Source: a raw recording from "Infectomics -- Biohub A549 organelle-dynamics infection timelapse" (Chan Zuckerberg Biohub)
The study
Live A549 human lung adenocarcinoma cells carrying fluorescent reporters were imaged in 3D over time on Mantis, a correlative label-free and light-sheet microscope, in three conditions: uninfected, dengue virus (MOI 5) and Zika virus (MOI 5), with 81 fields each for this marker. The collection records organelle and cell dynamics during infection.

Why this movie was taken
It is one field of the dengue well, B3; nobody chose it for what it shows, and it may be uneventful. Left panel: fluorescence, green = CAAX-mScarlet (plasma membrane), magenta = H2B-IFP (nucleus). Right panel: label-free phase of the same field, one plane. No channel reports which cells are infected. There are 11 frames, 120 min apart, from 5 h to 25 h after infection, taking the archive's 'hours post perturbation' as the first frame; 0.260 µm per pixel. The fluorescence is a projection that may not span the cells' whole depth, reduced in size, with gamma 0.7 and fixed contrast; the brightest parts can saturate. Bleaching, drift and focus were not corrected. Fields of one well can overlap, so they are not independent replicates.

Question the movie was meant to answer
What, if anything, changes in the cells' membranes, nuclei, shape, number and phase appearance over this period in the dengue well, and how does it compare with the uninfected and Zika wells?

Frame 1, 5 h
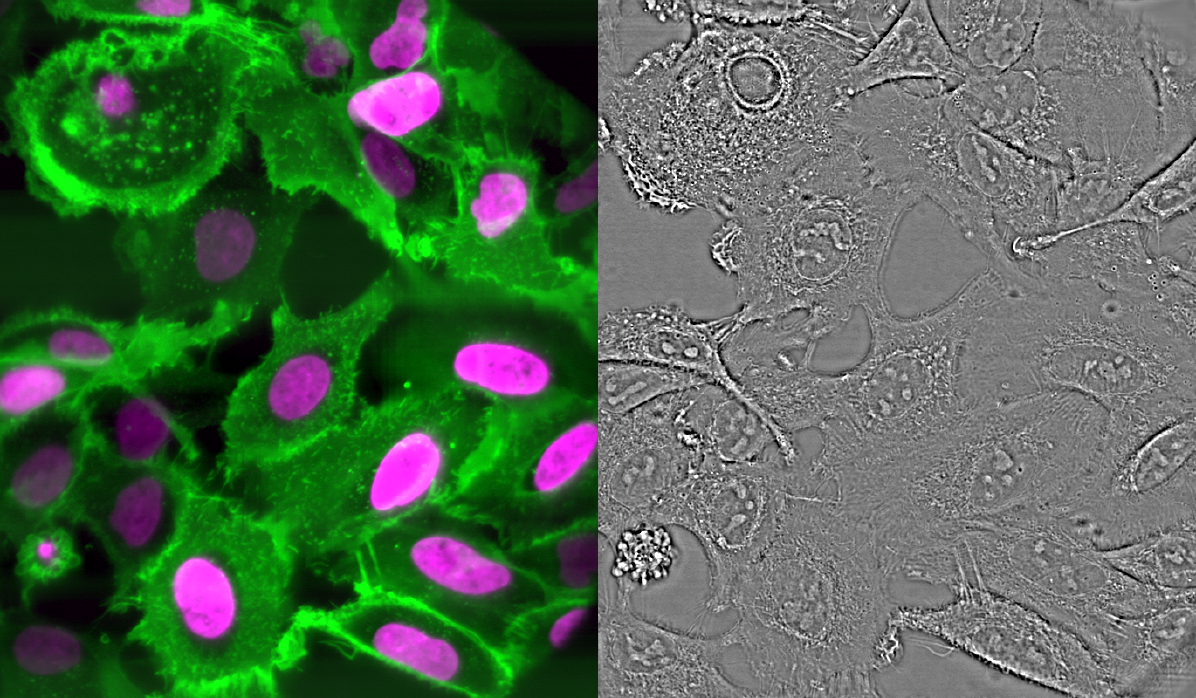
These are A549 cells, a lung adenocarcinoma epithelial line that spreads flat, adheres to its neighbours and keeps dividing and crawling. CAAX-mScarlet carries a lipid anchor that holds it in the inner leaflet of the plasma membrane, so it outlines ruffles, fine surface protrusions and some internal membranes. H2B-IFP is built into nucleosomes and reports chromatin shape and compaction. Phase adds nucleoli, granules and vacuoles.

Dengue virus is known to enter by endocytosis and to replicate on remodelled ER membranes, with new virions usually appearing after roughly half a day; in U2OS cells a viral-protease reporter began to respond at about 8 h (PMC9640912). The movie therefore asks whether membranes, nuclei or survival change as that cycle runs. No reporter marks infected cells, so infection of any one cell is an inference.

At 5 h most cells look healthy. They form an incomplete monolayer with cell-free gaps, most nuclei are smooth ovals with distinct nucleoli, and short protrusions stud their surfaces and edges. The wide cell-to-cell range in both markers probably reflects uneven reporter expression. Two cells differ. A broad, granular cell at upper left holds a vacuole about 13 µm across, membrane-marker puncta and only a small patch of H2B; its thick membrane rim suggests a tall cell, so the patch may be just the part of a larger nucleus inside the imaged depth. A shrunken, blebbed body at lower left with condensed chromatin is probably apoptotic. Both could predate any viral effect. No mitotic figure is evident.

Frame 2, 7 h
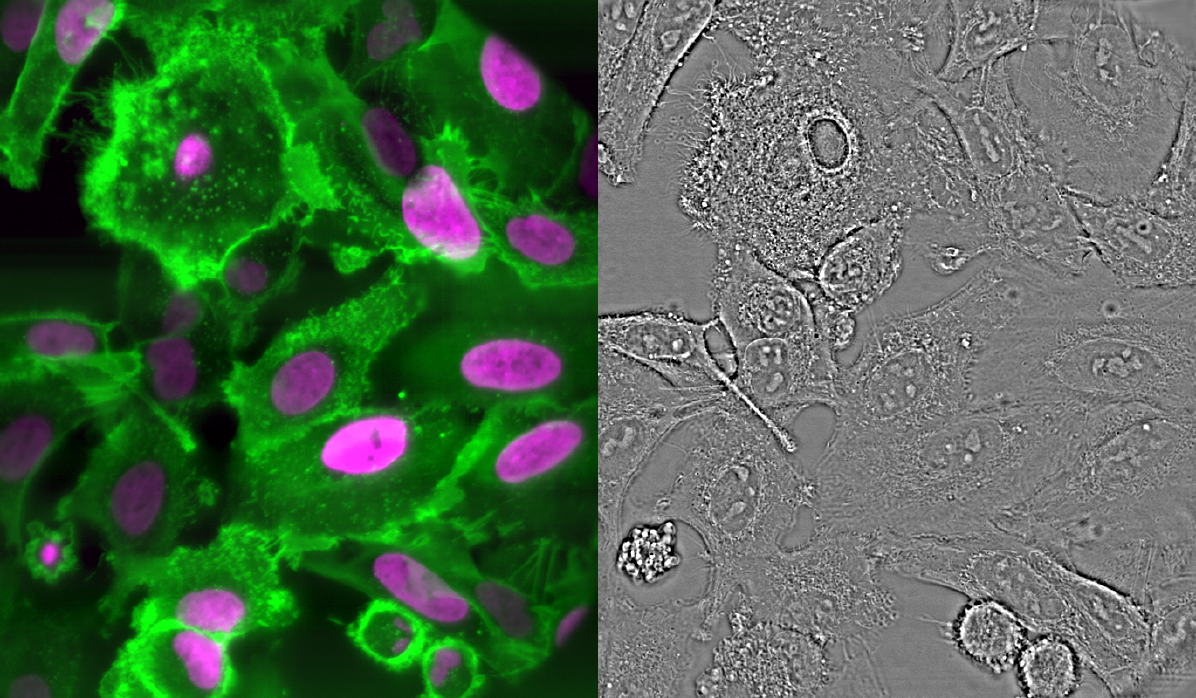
The population is still cycling and crawling two hours on, so any infection has not visibly stopped either process. Near the lower right, two neighbouring round cells with small chromatin masses now sit where a single elongated cell lay, and are probably daughters just after cytokinesis. Below the large granular cell, one dim, broad nucleus has apparently been replaced by two smaller ones in adjacent, compact cells, most simply a second division. The mitoses themselves fell between frames. In the lower-left cell one large nucleus has given way to two, with a bright membrane boundary between them, which could be a third division or a neighbour moving in.

The granular cell has crawled toward the field's centre while the apoptotic body stayed put, so this is real migration rather than drift. It trails fine fibres, probably retraction fibres, and keeps its puncta. Its H2B patch is still small, so either the nucleus is compact or most of it still lies outside the imaged depth. Its vacuole is smaller and oval, about 11 by 13 µm, perhaps losing fluid or being squeezed as the cell moves. This active motility argues against imminent death. No widespread viral effect is evident.

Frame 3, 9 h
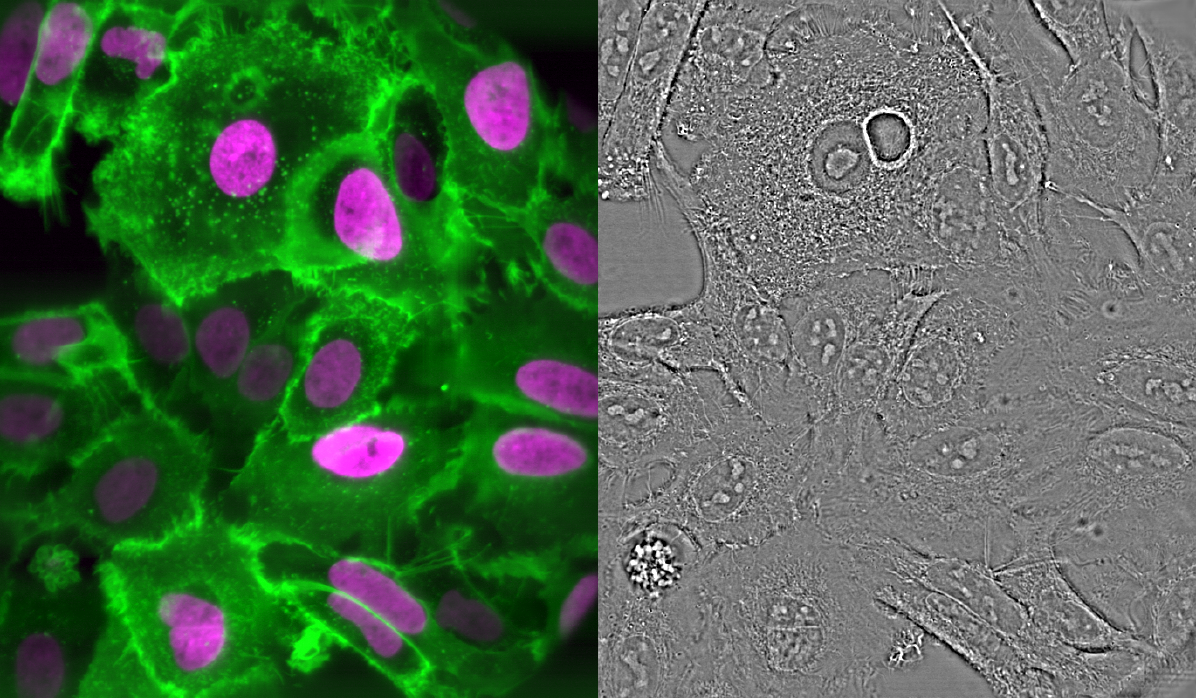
The cell-free gaps are closing as cells respread and crawl, which fits growth rather than a spreading cytopathic effect. The large granular cell has flattened further and now shows a broad, evenly textured nucleus with a single large nucleolus. Its H2B area and its total H2B signal have both risen about fourfold. Decompaction alone would enlarge a nucleus without adding signal, so most of this nucleus was probably outside the imaged depth while the cell was thick, and settled into it as the cell spread. The earlier small patch was therefore not terminal pyknosis. Its puncta persist, and its vacuole, still about 11 by 13 µm, sits beside the nucleus.

The lower-left pair of nuclei now lies pressed together in one spread cell, with a straight line between the lobes in phase and no membrane wall across the cytoplasm. A binucleate cell, formed when daughters failed to separate or two cells fused, is the likely reading, though one cell could have left the field.

The three dim cells in the centre have spread, consistent with interphase. The two round presumed daughters are gone. An added elongated nucleus suggests one has flattened; the other's fate is unclear. The apoptotic body stays granular in phase and blebbed in CAAX, but only a faint spot of its H2B remains in the imaged depth.

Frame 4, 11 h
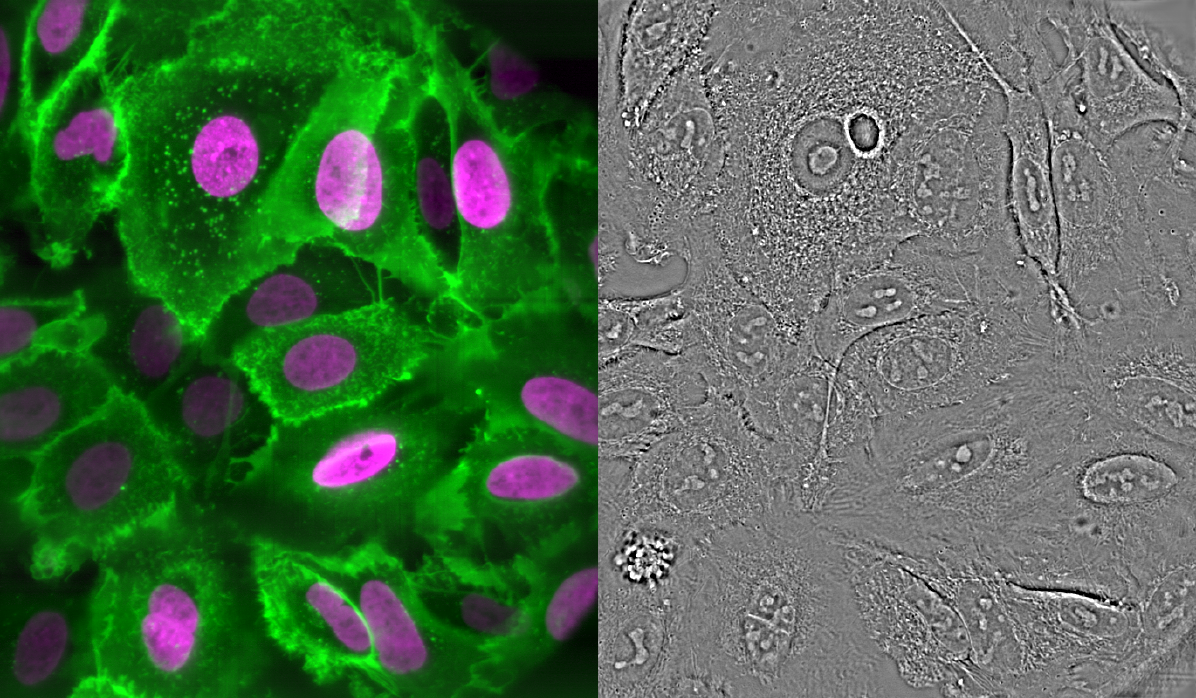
The cells are mainly crawling and rearranging, with no visible sign that infection is slowing them. The upper-left gap has nearly closed as neighbours spread into it. The three dim cells, probably including the presumed daughters, have separated: one nucleus now sits between the large upper cells and the densely stippled cell, and another has moved down. The stippled cell has broadened and its nucleus has turned, probably as its cytoskeleton reoriented. Thin strands join it to the cell above, either retraction fibres or lingering contacts. Along the right, a bright-nucleus cell has moved down beside the slender dim one, whose narrowed nucleus suggests crowding. The lower-left twin nucleus keeps its two lobes and the line between them, so it is stable rather than about to separate.

The granular cell keeps its puncta and broad nucleus, but its vacuole is clearly smaller, about 8 by 10 µm. Fluid loss or partial fusion with other membranes could explain this, though a change in focal plane could contribute. Vacuoles and puncta are not specific to dengue. No new death or mitotic figure is evident.

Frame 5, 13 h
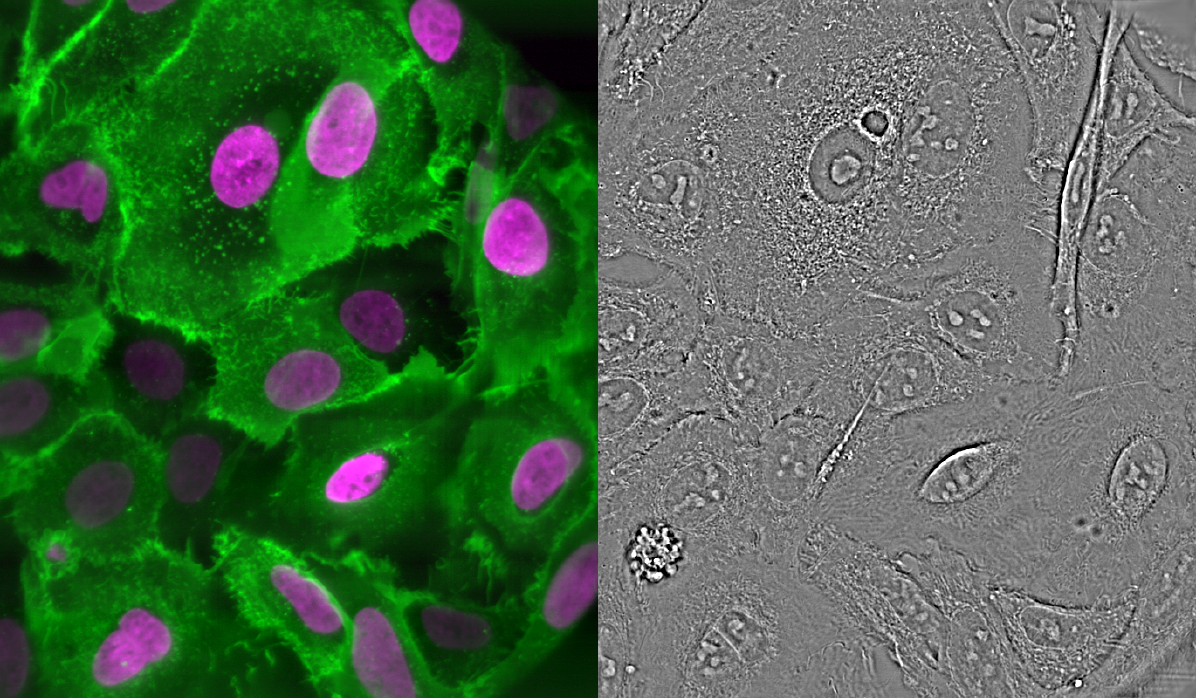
Directed crawling continues, with no widespread cytopathic change visible. The dim cell above the stippled one has crossed to the right into the gap, while a thin tail, probably its own, still ends where it did at 11 h: rear adhesions have apparently not released. The slender cell on the right has become a long, thick spindle with a very narrow nucleus as its bright-nucleus neighbour slides down past it. Crowding or lost adhesion could explain this; infection cannot be inferred. The stippled cell has flattened, with sparser protrusions, as expected if spreading draws on folded membrane.

The brightest nucleus, near the centre, covers about a third less area than at 11 h, yet its mean H2B signal has not risen and its total has fallen by a similar fraction. That is not chromatin condensation; the nucleus has more likely rounded or tilted partly out of the imaged depth, and its nucleoli remain distinct. The granular cell's vacuole has shrunk to about 7 µm, while its puncta persist.

The apoptotic body's H2B spot is brighter again and its blebs remain outlined by CAAX, so its condensed chromatin has persisted and the dimming at 9 and 11 h was probably a matter of depth.

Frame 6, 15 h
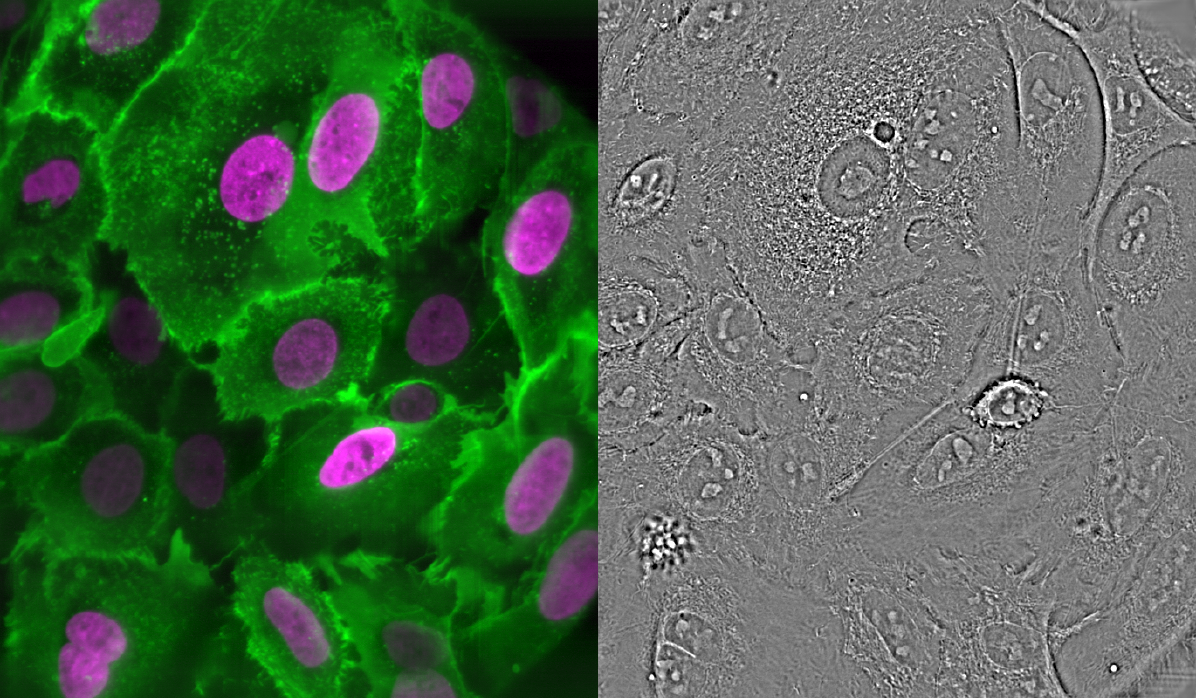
The monolayer is still filling in: the dim cell has flattened across the gap below the upper cells, its nucleus now broader. The main change is that the slender spindle has gone from the right side, and a compact, refractile cell with a membrane-rich rim and small dim nucleus sits beside the brightest nucleus. This is most simply the spindle after its upper adhesions released and it contracted; a thin fibre still runs up toward its old position. The intact nucleus and visible nucleoli argue against mitotic rounding or advanced apoptosis. A second fibre links it to the old lower-left anchor, so that tail's owner is uncertain.

The brightest nucleus has lengthened again and most of its total H2B signal has returned, with clear nucleoli, as expected if it had only tilted or rounded at 13 h. The granular cell's vacuole is down to about 6 µm, less than half its width at 5 h, and stays sharply outlined, so the shrinkage is hard to blame on focus alone. Its puncta persist. In the cell beside it, a rosette of lost membrane signal could be a local ruffle or retraction. No general cytopathic effect is visible.

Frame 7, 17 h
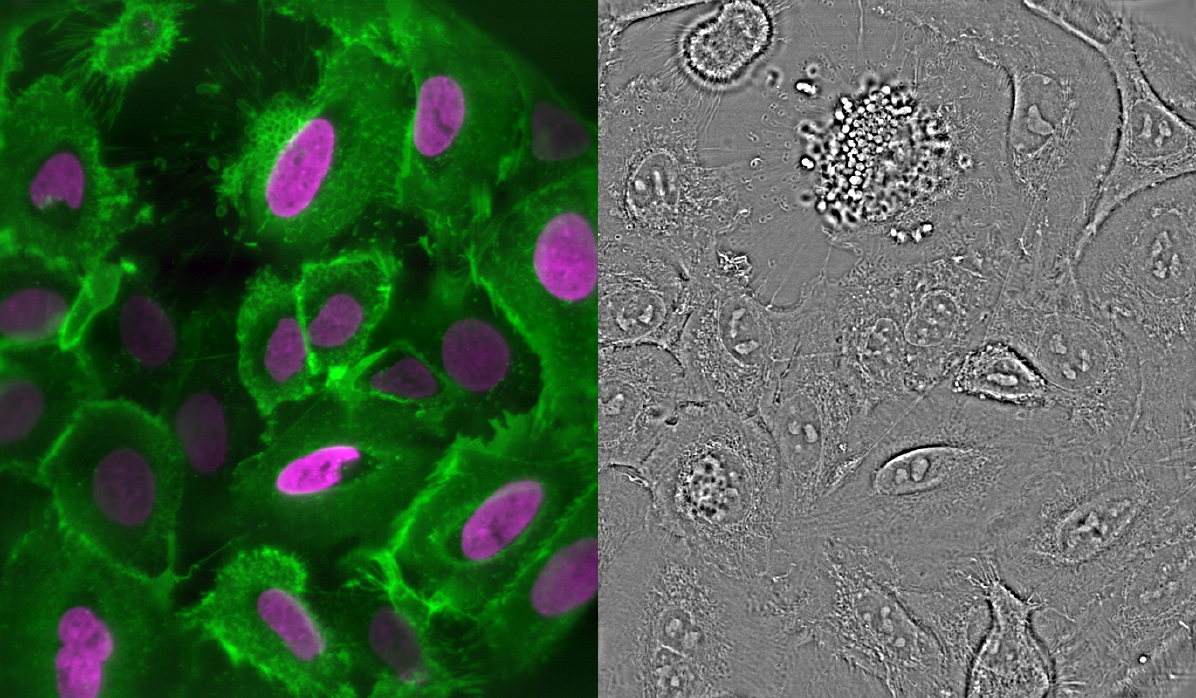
The field's first large loss has occurred: the granular cell has most likely died and fragmented. Its nucleus is gone, and its territory is bare except for fine fibres and small membrane rings. CAAX-positive rings about 2 µm across crowd beside the surviving neighbour's tilted oval nucleus, matching a refractile cluster in phase. They are probably blebs or apoptotic bodies lying on that neighbour, although vacuolation of the neighbour is possible. Its migration, spreading and broad nucleus had not predicted long survival.

Division continues. Two adjoining nuclei with a membrane boundary replace the stippled cell's single one; each carries about half of that nucleus's H2B signal, as sister nuclei should. At the bottom edge a cell has contracted into a tall, refractile shape, and a tight spray of separate H2B specks lies at its base beside the dim nucleus. The specks look like condensed chromosomes just inside the imaged depth, so this is probably a mitotic cell. At the upper left another cell has rounded, with retraction fibres and little H2B signal, so mitosis and death remain unresolved there.

The compact cell is respreading into a triangle, supporting contraction over death. The old apoptotic body now appears over a neighbour's nucleus, adhering or perhaps engulfed. Infection cannot be assigned as the cause.

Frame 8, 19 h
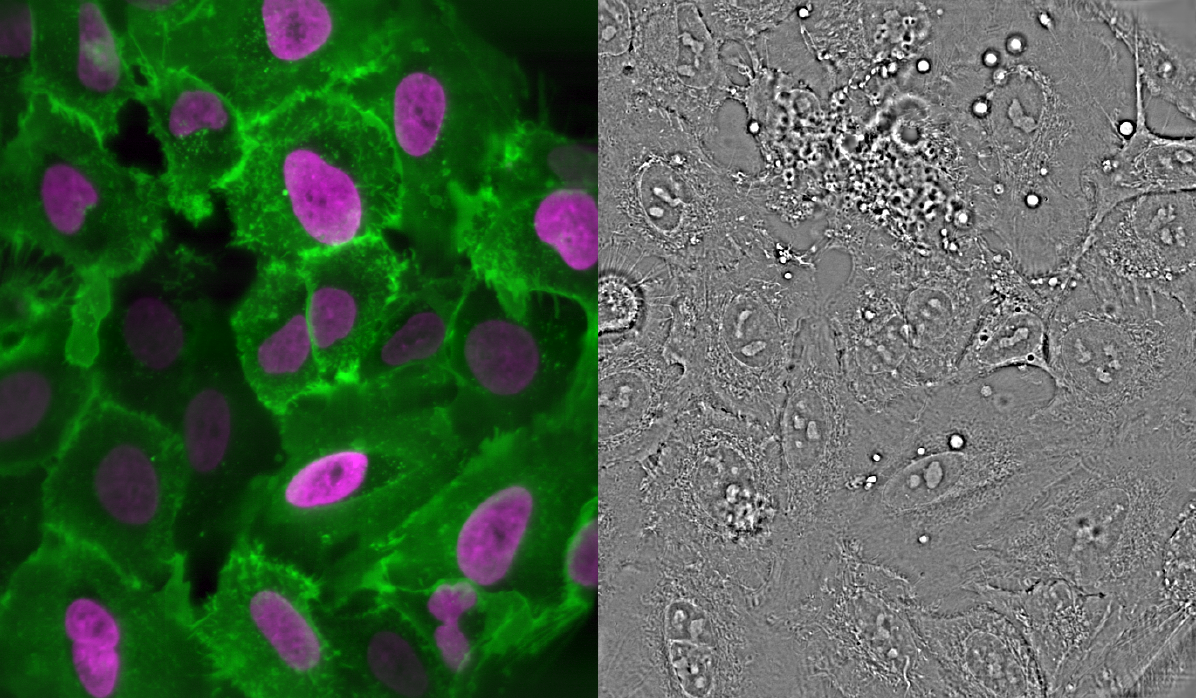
The monolayer is refilling the space left by the dead granular cell. Its CAAX-positive rings are gone, while its phase-dense debris has spread out and refractile spheres lie scattered across the field, so its apoptotic bodies are probably losing membrane and dispersing. The neighbour beneath has spread with a broad, intact nucleus; whether all the vesicles above it are debris or some are its own vacuoles cannot be told.

The rounded upper-left cell has disappeared, and two flat, H2B-positive cells of similar total signal now occupy that area, one with membrane puncta in its nuclear indentation. Division with rapid respreading is the likely explanation, though either could have migrated in. At the left edge another cell has rounded, with retraction fibres, and its H2B has shrunk to a faint speck. Mitotic chromatin lifted above the imaged depth could explain this; death remains possible.

The triangular cell has flattened. Where the bottom cell had contracted around a spray of H2B specks, one constricted, multi-lobed nucleus now lies in a spread cell. That is most simply the same cell leaving mitosis with its chromatin in one irregular nucleus, as in failed segregation, though a sister may have left the field. The old apoptotic body sits beside its host's nucleus, compatible with engulfment. No general cytopathic effect is visible.

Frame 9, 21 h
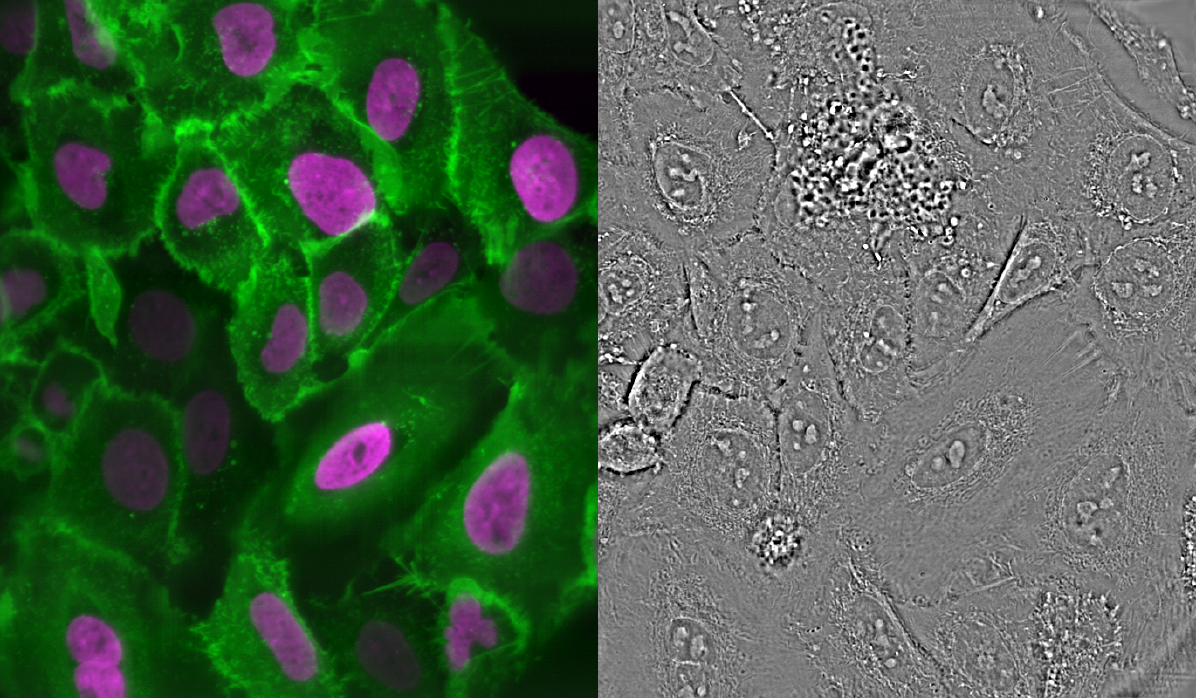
The monolayer keeps dividing and sealing: neighbours have spread across the upper-left and central gaps, and the stippled cell's two daughter nuclei have drawn apart while their membrane boundary persists. At the left edge, two small, refractile cells with dim, compact nuclei sit side by side near where one flat nucleus lay, most simply a new division. The previously rounded cell's place now holds a flat, nucleated cell, favouring mitosis or transient rounding over death. Identities are uncertain, because the rounded cell's daughters could instead have moved down.

The dead granular cell's debris has gathered into a dense, vesicle-like cluster spanning the neighbour and the smaller cell beside it, both with intact nuclei, while most scattered spheres have gone. Adherent debris, uptake or vacuolation by the living cells all remain possible. The old apoptotic body has moved to its host's border, as loosely adhering debris would.

The lobed-nucleus cell is now coarsely granular with a membrane-rich rim, perhaps early stress or death, and its nucleus now shows several lobes. Its chromatin remains present, and infection cannot be assigned.

